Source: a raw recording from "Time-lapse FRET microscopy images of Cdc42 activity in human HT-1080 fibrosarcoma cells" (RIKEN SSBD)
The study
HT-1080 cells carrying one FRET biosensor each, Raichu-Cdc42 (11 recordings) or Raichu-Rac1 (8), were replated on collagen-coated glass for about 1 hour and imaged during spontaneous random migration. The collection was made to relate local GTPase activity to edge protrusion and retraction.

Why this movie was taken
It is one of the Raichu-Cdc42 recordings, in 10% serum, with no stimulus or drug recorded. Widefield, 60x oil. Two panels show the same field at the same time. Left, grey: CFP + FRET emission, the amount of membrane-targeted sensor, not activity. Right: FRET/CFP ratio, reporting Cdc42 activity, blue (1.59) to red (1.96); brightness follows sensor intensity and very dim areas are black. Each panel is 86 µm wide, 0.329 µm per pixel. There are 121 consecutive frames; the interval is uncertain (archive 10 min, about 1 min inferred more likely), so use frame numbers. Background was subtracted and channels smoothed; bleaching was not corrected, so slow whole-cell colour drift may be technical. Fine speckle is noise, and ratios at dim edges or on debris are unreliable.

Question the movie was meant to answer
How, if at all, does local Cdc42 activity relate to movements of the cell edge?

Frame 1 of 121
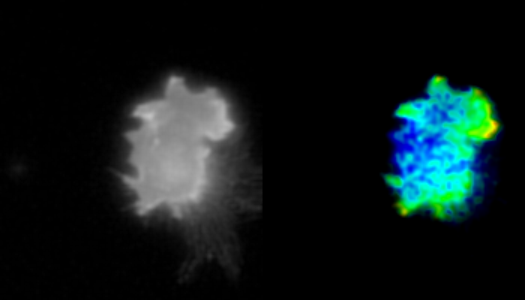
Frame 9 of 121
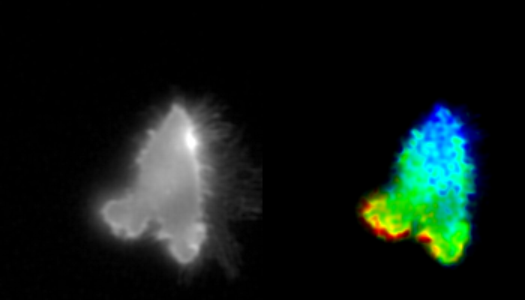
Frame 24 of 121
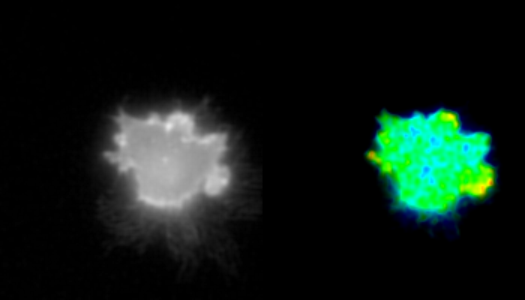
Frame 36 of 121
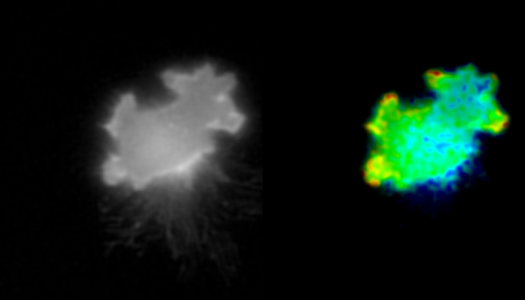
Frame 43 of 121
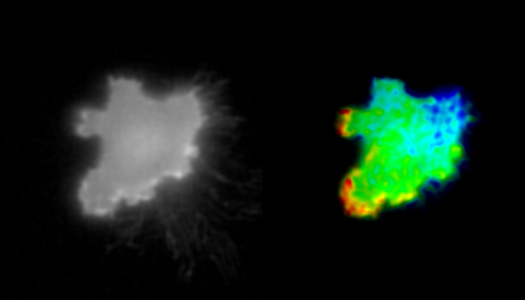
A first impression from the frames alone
Front switching looks quasi-periodic, with Cdc42 activity alternating between opposite flanks about every 14-19 frames. Seen: on the sampled frames the fibre-free flank is strongly active near frames 7-11, 35-43, 54-59, 76-79, 90-97 and 110-111, with only a small active tip at 25. It is low near 14-18, 45-49, 66-73, 86, 103 and 117. The fibre-bearing flank is roughly in antiphase: active near 1-4, 18-24, 35-36, 45-55, 66-73, 83-86, 103-107 and 117-121, and low near 9-11, 38-43, 58-62, 76-79, 93-97 and 110. The notes treat these as separate reversals or competitions. The fairly even spacing suggests an oscillator instead. Established: Cdc42 oscillates between poles in fission yeast, and excitable GTPase/actin networks can oscillate. Inference: delayed negative feedback plus a shared pool of activators could give antiphase flanks in a cell described as migrating randomly. Caution: I read this by eye from unevenly sampled sheets, only about seven cycles exist, and frames 25-36 fit poorly because both flanks are active together.

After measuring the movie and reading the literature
Cell front flips sides about every 17 frames
In this wandering cancer cell, the side with high Cdc42 activity and a protruding edge trades places with the opposite side and returns about every 17 frames in the second half of the movie; this is more regular than randomly placed lobes, but no internal clock was shown, and of four cells measured two recur clearly, one weakly and one not at all.

A wandering cell could choose each new front at random, or swap fronts in a rhythm. The first reader proposed a 14-19 frame oscillator alternating between a fibre-free and a fibre-bearing flank.

The limits come first. The oscillator claim must beat simple refractory alternation, and mostly does not: my simulation with variable lobe lifetimes and the next lobe opposite is exceeded on one of three statistics in this cell (p=0.008) and on none in two others. The 17-frame recurrence is significant in frames 61-121 but not in frames 1-60, where a cycle is missing. Nothing was perturbed, so cause and mechanism are untested.

What is seen: rim Cdc42 ratio over the whole movie dips at lag 9 and returns at lags 17 and 34, unlike all 600 matched random fields. The edge, measured without colour, recurs at lag 16 (p=0.0025). Opposite sides are in antiphase, r=-0.47 without subtracting the cell mean. Following boundary markers instead of angles gives the same lag and r=-0.49; changing the detrending or removing sensor intensity does not abolish it. Averaging or processing is therefore an unlikely source of the timing, though lobe thickness may add to the ratio amplitude.

The flanks were misnamed. The axis runs lower-left to upper-right, while fibres point mostly down and right. The listed frames separate well on the left flank and poorly on the anti-fibre sector.

The simplest reading is that lobes live a characteristic time and suppress, or are followed by, one on the far side. What links the sides is inference. Edge movement leads Cdc42 by about half to one frame, as published for these cells; this favours one-minute frames and hence about 17 minutes per return.

Of four Cdc42 cells measured, two recur clearly. Cell03 recurs near lag 23, perhaps as a wave circling the edge (p=0.04, uncorrected), but its ratio peak weakens after intensity regression (p=0.10) and its edge peak is borderline (p=0.045). Cell01 is weak and cell10 negative. Seven Cdc42 and all Rac1 cells were not available.

The nearest paper, PMC4669460, already describes back-and-forth cells with wave-like protrusion and compensating retraction. I found no recurrence time or opposite-side Cdc42 correlation in the text read, and its figures could not be seen. Antiphase lamellipodia and rotating or oscillating shapes are known elsewhere. This is a new case of a known kind; all 19 recordings, tested against refractory alternation, would decide whether a clock exists.

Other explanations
(a) Clock with phase memory, the first reader's oscillator: about 12%. The test it needs, beating refractory alternation, came out mostly against: passed only at the second peak in 1 of 3 cells (this cell, p=0.008), failed in cell01 (p=0.52) and cell03 (p=0.39); no 17-frame peak in this cell's first half. Frames 61-121 are regular.
(b) Wave circling the edge as the main description of this cell: about 17%. For: tilted correlogram bands, about 4 band-passed turns in 121 frames. Against: direction bias 0.43, p=0.26. Cell03 has bias -0.71, p=0.04, uncorrected for 4 cells.
(c) Independent randomly placed lobes: about 4%; rejected.
(d) Optical or processing artefact: about 2% for the timing, since edge velocity shares it; higher for ratio amplitude.
(e) Retraction fibres setting the axis: measured directions do not support it.

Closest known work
Nearest: PMC4669460 (opened), same cell line and sensor, back-and-forth edge waves and compensating retraction; left as new are the measured recurrence time, the antiphase of Cdc42 itself, and the comparison with refractory alternation. PMC5436877 (opened, passages): melanoma on post arrays, persistent, random or oscillatory cells with two lamellipodia out of phase, modelled as a relaxation oscillator; PI3K hot spots, patterned substrate, not Cdc42. PMC2581918 (opened, passages): Dictyostelium elongation, rotation and oscillation by the same kind of angular correlogram, period 2.5-3.5 min; different organism and readout. PMC7380942 (opened, passages): Rac1/RhoA front oscillations and periodic waves to the rear; not opposite-side Cdc42 switching. PMC2573959 (opened, passages): HT1080 Rac1/Cdc42 FRET, 1-min frames, morphology precedes activity; no oscillation in passages read. PMC13279283 and PMC10014943: abstracts only.

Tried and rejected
Fibre axis as organiser. Random placement of lobes. Angular binning, detrending, colour clipping, rim depth and intensity as sources of the period in this cell. The same pipeline finds nothing in cell10, so it does not create the period automatically. Not established: rotation in this cell, a clock, recurrence in frames 1-60. Reported against: cell03 loses its significant ratio peak after intensity regression.

